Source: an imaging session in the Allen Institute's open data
# Fast motion turns down most of the inhibitory network in upper visual cortex

A high-contrast pattern racing across the visual field might be expected to recruit cortical inhibition. In the primary visual cortex of this quietly sitting mouse, it did the opposite. Stripes drifting at eight cycles per second lowered the activity of four interneurons in five below their level on a plain grey screen. Two small groups, mostly lying deeper, went against the fall. With slow stripes, three quarters of the cells shared a preference for vertical and horizontal stripes over oblique ones.

## The circuit and the experiment

Cortical interneurons release GABA and come in several families. Parvalbumin (PV) cells inhibit the bodies of excitatory neurons, and somatostatin (SST) cells inhibit their dendrites. VIP cells mainly inhibit other interneurons, while neurogliaform cells spread slow inhibition, especially in layer 1. Here a calcium indicator, jGCaMP8s, was targeted to all GABAergic cells together. The recording shows how the families' activity adds up, but it does not identify them.

The sample is 557 interneurons in one five-month-old female mouse, imaged about 11 times a second at eight depths from 38 to 294 µm. This spans layer 1, layers 2/3 and perhaps the top of layer 4. About 13 of the deepest are optical echoes of layer 1 cells, too few to move the overall percentages.

The mouse had no task, so the session says nothing about learning. For an hour she saw 1,097 drifting gratings of one stripe width in eight directions, each lasting two seconds and followed by one second of grey. Two blocks varied contrast from 5 to 80% at a drift rate of 1 Hz. Two varied drift rate from 1 to 15 Hz (25 to 375 degrees per second) at 80% contrast. There were also 23 blank trials and six minutes of grey midway. She walked for only 3% of the session and kept the wheel still on 80% of trials.

The stored stimulus times ran 20 seconds early and were realigned. Stimulus values were inferred from numbered conditions. Fluorescence rippled in step with each of the five drift rates, confirming them, but the directions, including which are vertical and horizontal, rest on the assumed order.

A response below is the change in fluorescence from just before a grating, in percent of the cell's baseline fluorescence. Counts of cells that rise or fall are statistically reliable ones, allowing 5% false discoveries.

## 1. The network is busy on grey and is turned down by fast motion

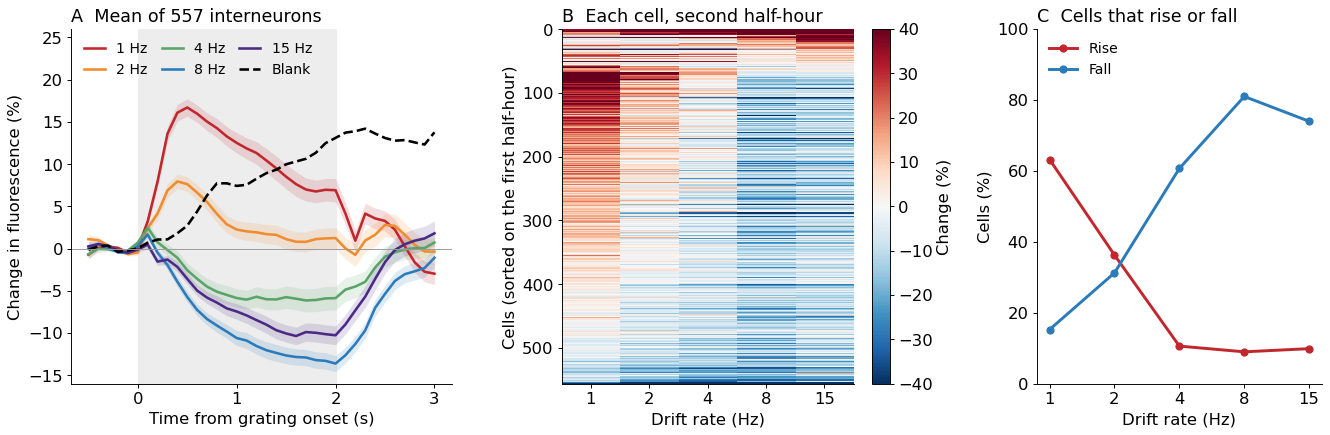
Drift rate set the sign of the response. At 1 Hz, 63% of cells rose and 15% fell. At 8 Hz, 9% rose and 81% fell. The mean response was +11% at 1 Hz, +3% at 2 Hz, −5% at 4 Hz, −10% at 8 Hz and −7.5% at 15 Hz. Half of all cells, 282, both rose at 1 Hz and fell at 8 Hz. The fall began about 0.2 seconds after onset and deepened until the grating ended. It reached every depth, including 58 of the 62 shallowest cells, in layer 1.

The cells had room to fall because they are active on grey. With the mouse still, mean fluorescence stood 31% above baseline during the long grey period and only 2.5% above it during 8 Hz gratings. The grey level was not fixed, being only 9% in the session's opening 20 seconds. When a grating was simply left out, activity climbed by 8%, as if recovering. That climb is a warning about the apparent excitation: averaged over two seconds, the 1 Hz response was not reliably larger than a blank. The suppression, in contrast, holds against blanks in 71% of cells.

The fall was not produced by movement, since 85% of cells showed it on still trials. Nor was it borrowed from the neuropil, the surrounding mesh of labelled fibres. It appeared in 91% of cells with no correction for that glow and in 74% with all of it subtracted. Each cell's 8 Hz response was nearly the same half an hour later (correlation across cells 0.96).

Mouse visual cortex is known to favour slow drift. Under anaesthesia its neurons peak near 3 Hz and drop to half by about 8 Hz (Camillo et al., 2020, PMC7477338). Weaker drive alone, however, would not push cells below their level on grey. A probable explanation is that fast gratings suppress the local excitatory cells, and most interneurons lose their input as a result. PV activity is known to track the excitatory population closely (Dipoppa et al., 2018, PMC5946730). Mouse visual cortex also works as an inhibition-stabilised network, in which driving inhibitory cells can end up lowering inhibitory firing (Sanzeni et al., 2020, PMC7324160). Excitatory cells were not recorded here, so reduced drive from the thalamus remains just as possible.

## 2. Two small groups go against the fall

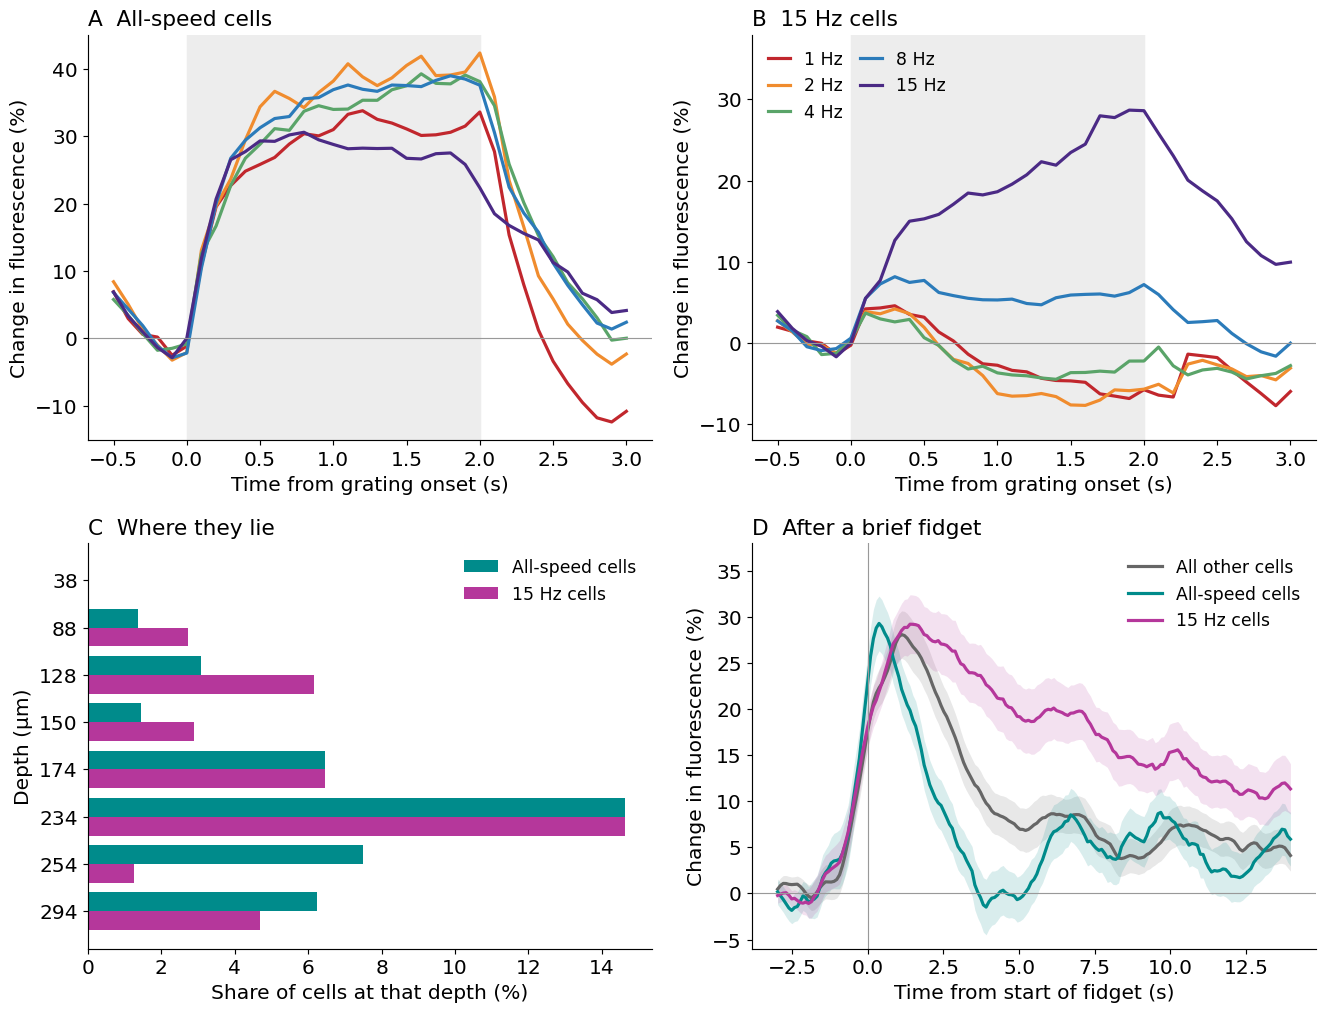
Thirty cells, 5% of the sample, both preferred high contrast and rose at 8 Hz. As a group they responded at every rate, so I call them all-speed cells. Cells picked in the first half-hour averaged +28 to +37% at all five rates in the second (panel A). That flat average blends two patterns: twelve deep cells grew from +31% at 1 Hz to +65% at 8 Hz, while the rest shrank from +23 to +10%. Unlike the majority, the group sat near its floor on grey and stayed on through a grating. Twenty-six of the 30 lay at 174 µm or deeper. They were dim, and only 14 showed the 8 Hz rise before the falling neuropil signal was removed, so their number and response sizes are uncertain.

Another 28 cells were not excited by slow, strong gratings but came on at the highest rate. In the second half-hour, such 15 Hz cells averaged −2.5% at 1 Hz, +6% at 8 Hz and +21% at 15 Hz, and they kept climbing for the whole two seconds (panel B). Twenty-three of the 28 rose even without neuropil correction. Both groups were commonest at 234 µm, where together they made up 29% of the cells.

The all-speed cells are natural suspects for causing the general suppression. They were already rising about 0.1 seconds after onset, one imaging frame before the others began to fall. Repeats of the same grating neither confirm nor clear them. At 8 Hz, a larger response in these cells went with slightly more activity in the majority (correlation 0.3). At 15 Hz that link vanished, and with the mouse still their activity levels were opposed (−0.4). Shared arousal pushes such correlations up, and neuropil removal can push them down.

My guess is that the all-speed cells are SST cells, which are known to favour large, high-contrast gratings, or PV cells with strong feedforward input. The 15 Hz cells may receive a fast visual channel, or may be released when their own inhibitors fall quiet. Release alone fits poorly, because the majority was quietest at 8 Hz, where these cells responded only weakly.

## 3. Most cells share a preference for vertical and horizontal stripes

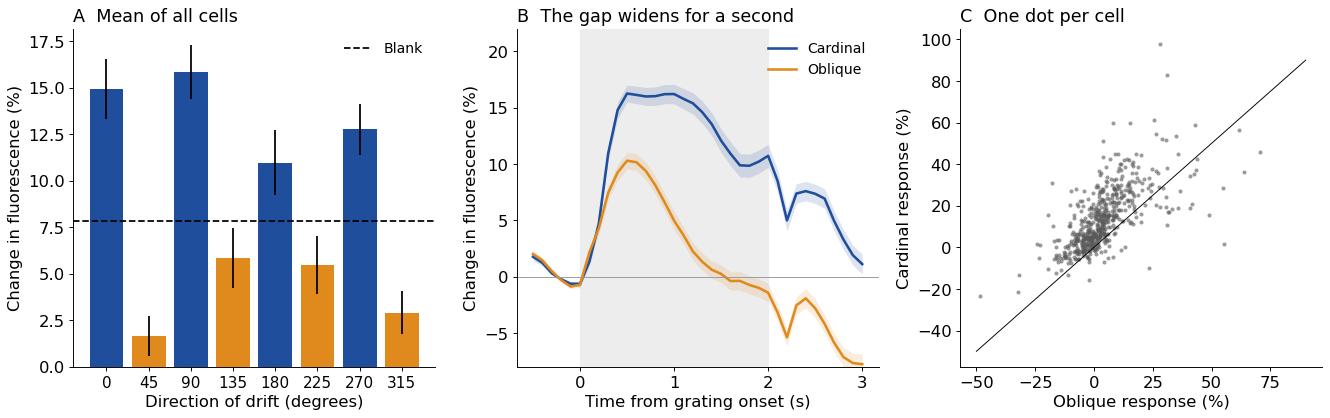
Mouse cortex has no orientation columns, so averaging hundreds of interneurons might be expected to wash out their preferences. It did not. For 1 Hz gratings of at least 20% contrast, the four cardinal directions (vertical or horizontal stripes) gave a mean response of +13.6%. The four obliques gave +3.9%. In all, 425 cells (76%) reliably favoured cardinals and only 28 favoured obliques. With directions shuffled, 99% of shuffles produced at most one cardinal cell.

The bias appeared in all four blocks and in 66 to 92% of the cells at each depth. It survived full neuropil subtraction in 67% of cells, and the mouse moved no more for one set of directions than for the other. It was present even at 5% contrast, but it vanished at 8 Hz.

The preference took time to develop. The two responses were alike for the first 0.2 seconds, 6 points apart at half a second, and 13 points apart at 1.2 seconds. Cardinal gratings held the network up, while oblique gratings let it sink back. Blank trials fell between the two, so the bias may be partly a suppression by obliques.

Mouse visual cortex is known to over-represent cardinal orientations, and mice discriminate them better early in training (Wiesbrock et al., 2022, PMC9588922). Interneurons that pool many excitatory neighbours would average away individual preferences and keep whatever bias those neighbours share. The slow growth suggests that recurrent circuits amplify it. That is an interpretation: eye movements, which were not measured, could also differ between directions and build up over a second.

## 4. Contrast raises some cells and lowers others

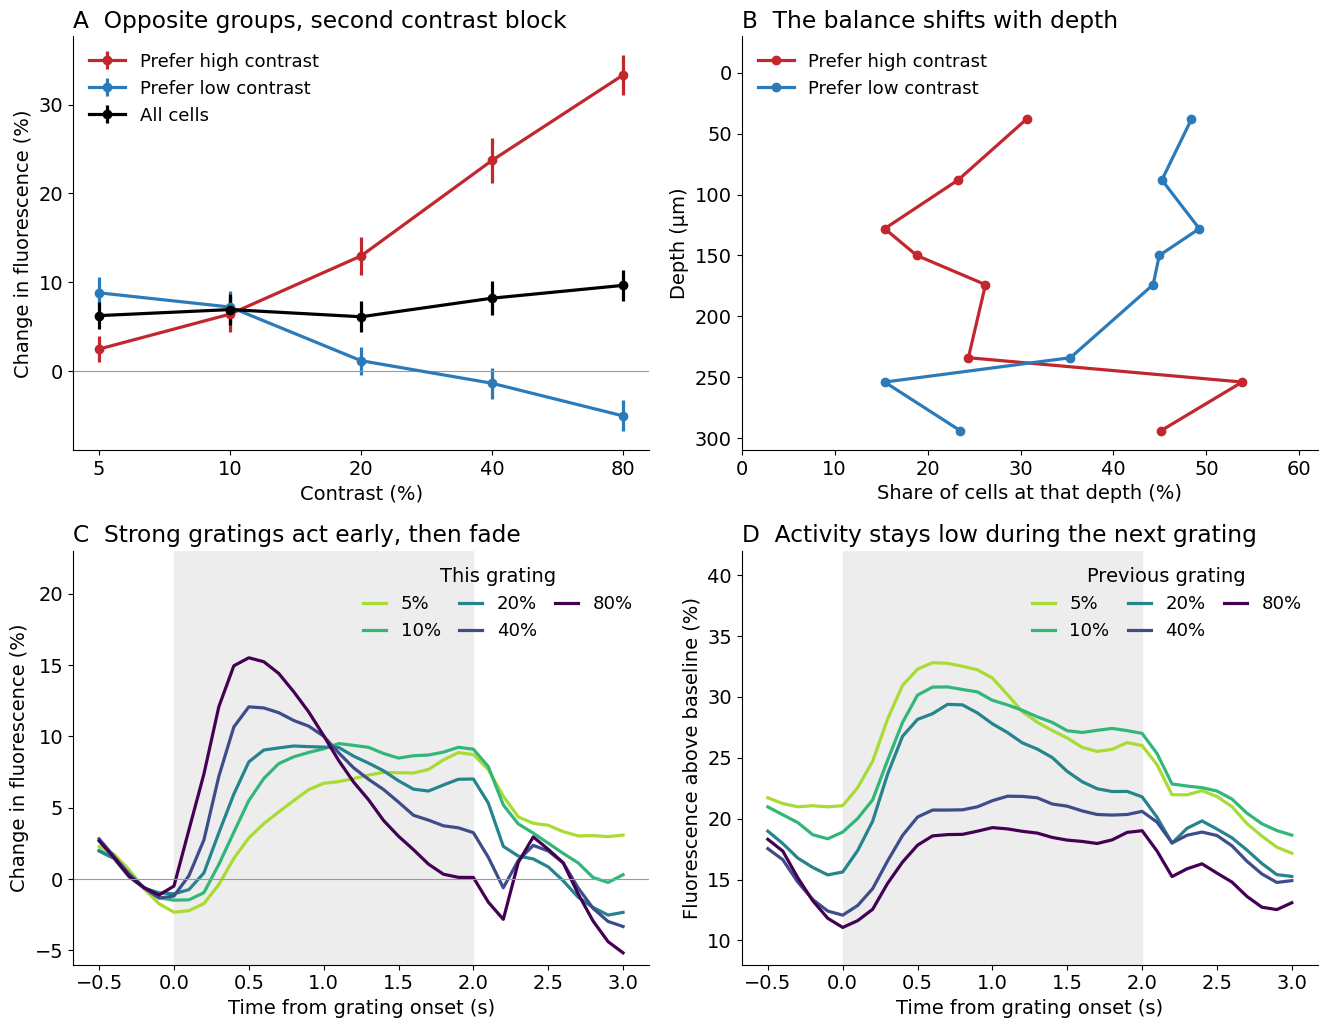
Across a sixteenfold range of contrast, the population response averaged over two seconds stayed between +6.5 and +8.2%, with no reliable difference. This steady mean hid two opposed groups, the two sides of a continuous spread. In 163 cells (29%) the response grew with contrast, and in 224 (40%) it shrank. Cells sorted in the first contrast block kept their character in the second (panel A). From the lowest contrast to the highest, one group went from +3 to +33% and the other from +9 to −5%.

The balance shifted with depth (panel B). Down to 174 µm, cells preferring low contrast outnumbered those preferring high contrast by 48% to 23%. At the two deepest levels, leaving out the echoes, the shares were reversed, 19% to 50%. A strong grating therefore shifts activity toward the deeper interneurons.

This resembles the known opposition between VIP cells, which favour low contrast, and SST cells, which favour high contrast (Millman et al., 2020, PMC7591255). These families inhibit each other, which could make the seesaw. Two details differ from that account. The low-contrast cells here rose about as much on blank trials as for faint gratings, so they are better described as suppressed by contrast. And although they preferred faint front-to-back motion to its opposite (+14% against +6%), as VIP cells do, one vertical direction worked equally well. The group is probably a mixture. Another family, the Sncg cells, is known to be almost uniformly suppressed by gratings (Bugeon et al., 2022, PMC9279161).

## 5. The cells adapt over seconds but not over the hour

The steady mean also hid a reversal in time (panel C above). An 80% grating drove the population to +15% at half a second, but only +1% remained at the end, and 91% of cells sagged. At 5% contrast, activity crept upward throughout. The curves crossed at about one second: early on, 54% of cells favoured high contrast, but by the end 59% favoured low. In the drift-rate blocks the same strong grating faded less, from +15 to +7%, so the sag depends on what surrounds it.

A strong, slow grating also weakened the next response. In its first second, that response averaged +10.6% after a 5% grating and +4.2% after an 80% grating. The carry-over was reliable in 59% of cells and held on still trials. About half of this gap comes from a brief burst at the strong grating's end, still fading as the next began. But the cells also started lower and stayed lower (panel D), by about 11 points whether the two gratings were parallel or perpendicular (standard error about 3). By the following grating only about a fifth of that drop remained. Dimming by dilating blood vessels probably adds little, since the resting glow of rarely active cells fell only about 1%.

The two contrast groups carried the effect differently. High-contrast cells lost gain: their response to a strong grating fell from +35% after a faint one to +18% after another strong one. Low-contrast cells responded as before, but from a level 13 points lower.

Nothing comparable accumulated over the hour. The early response to the 80%, 1 Hz grating was between +14 and +17% in all four blocks, with no downward trend.

Depression of synapses from weakly tuned inputs could produce the lost gain, and slow inhibition within the cortex the lingering suppression. The recording cannot test either.

## 6. A fidget recruits more cells than a grating does

The mouse made 45 isolated fidgets, typically lasting 1.4 seconds and moving the wheel less than 2 cm. They came with a surge that began before the wheel clearly turned and peaked, on average, at +28%, well above the peak for a strong grating. Activity rose in 509 cells (91%) and fell in three. Randomly chosen moments gave changes within about 4%. A shift in focus should brighten some cells and dim others, whereas this surge was almost wholly positive at all depths and outlasted the movement.

The groups defined by vision let go of the surge at different rates (second figure, panel D). The all-speed cells had fallen to half by 1.9 seconds after the fidget began, and the whole population by 3.2 seconds. The 15 Hz cells took about 9 seconds (plausibly 5 to 14). Slow calcium clearance is an unlikely cause, since their response to a grating halved within a second of its end. That response also nearly doubled when the mouse moved, from +19 to +34%.

Sustained movement was more selective. During the one long walk, about 70 seconds at 4 cm per second on grey, 46% of cells rose by more than 10 points and 27% fell by as much. The 15 Hz cells gained 51 points, while the all-speed cells did not change. This rests on a single episode, although it fits the known split between interneuron types that favour running and those that favour rest (Bugeon et al., 2022). A plausible reading is that a fidget marks a burst of arousal that excites the whole local network, while lasting neuromodulation holds only certain types up.

## 7. A few cells report the shared signals, but direction takes many

A linear readout, trained on one half-hour and tested on the other, shows how widely each signal is spread. Five randomly chosen cells told a 1 Hz grating from an 8 Hz grating on 86% of trials. The activity of ten cells ranked a moving trial above a still one 94% of the time. Five cells told perpendicular gratings apart on only 64% of trials, and opposite directions on 55%. Chance is 50% throughout.

In identifying which of eight directions was shown, where chance is 12.5%, twenty random cells reached 41%, 100 reached 69%, and all 557 reached 84%. The neuropil gave 61%, so much of this information is also present in the surrounding fibres. Contrast was identified among five levels on 59% of trials by the full population. The population's two-second mean did no better than chance (18% against 20%), because its early rise and late fall cancel. With those two phases kept apart it reached 32%.

The likely reason for these differences is the pooling described above. Signals that move the whole local circuit are copied into nearly every interneuron. Direction is weak in a typical cell and unevenly spread: the ten best-tuned cells reached 47%, beating twenty random ones.

## What this session suggests

In this mouse, most upper-layer interneurons moved together, although contrast pulled them apart. They were active on grey, lifted by fidgets and slow cardinal stripes, and lowered by fast motion or recent high contrast. About one cell in ten broke from the rest when motion was fast. Whether this holds in other animals, or in a mouse that runs, cannot be told from one session, and calcium in cell bodies is only an indirect measure of the inhibition delivered. The account does make two testable predictions. Nearby excitatory cells should also fall below their grey-screen level at 8 Hz, and the all-speed and 15 Hz cells should prove to be different molecular types.

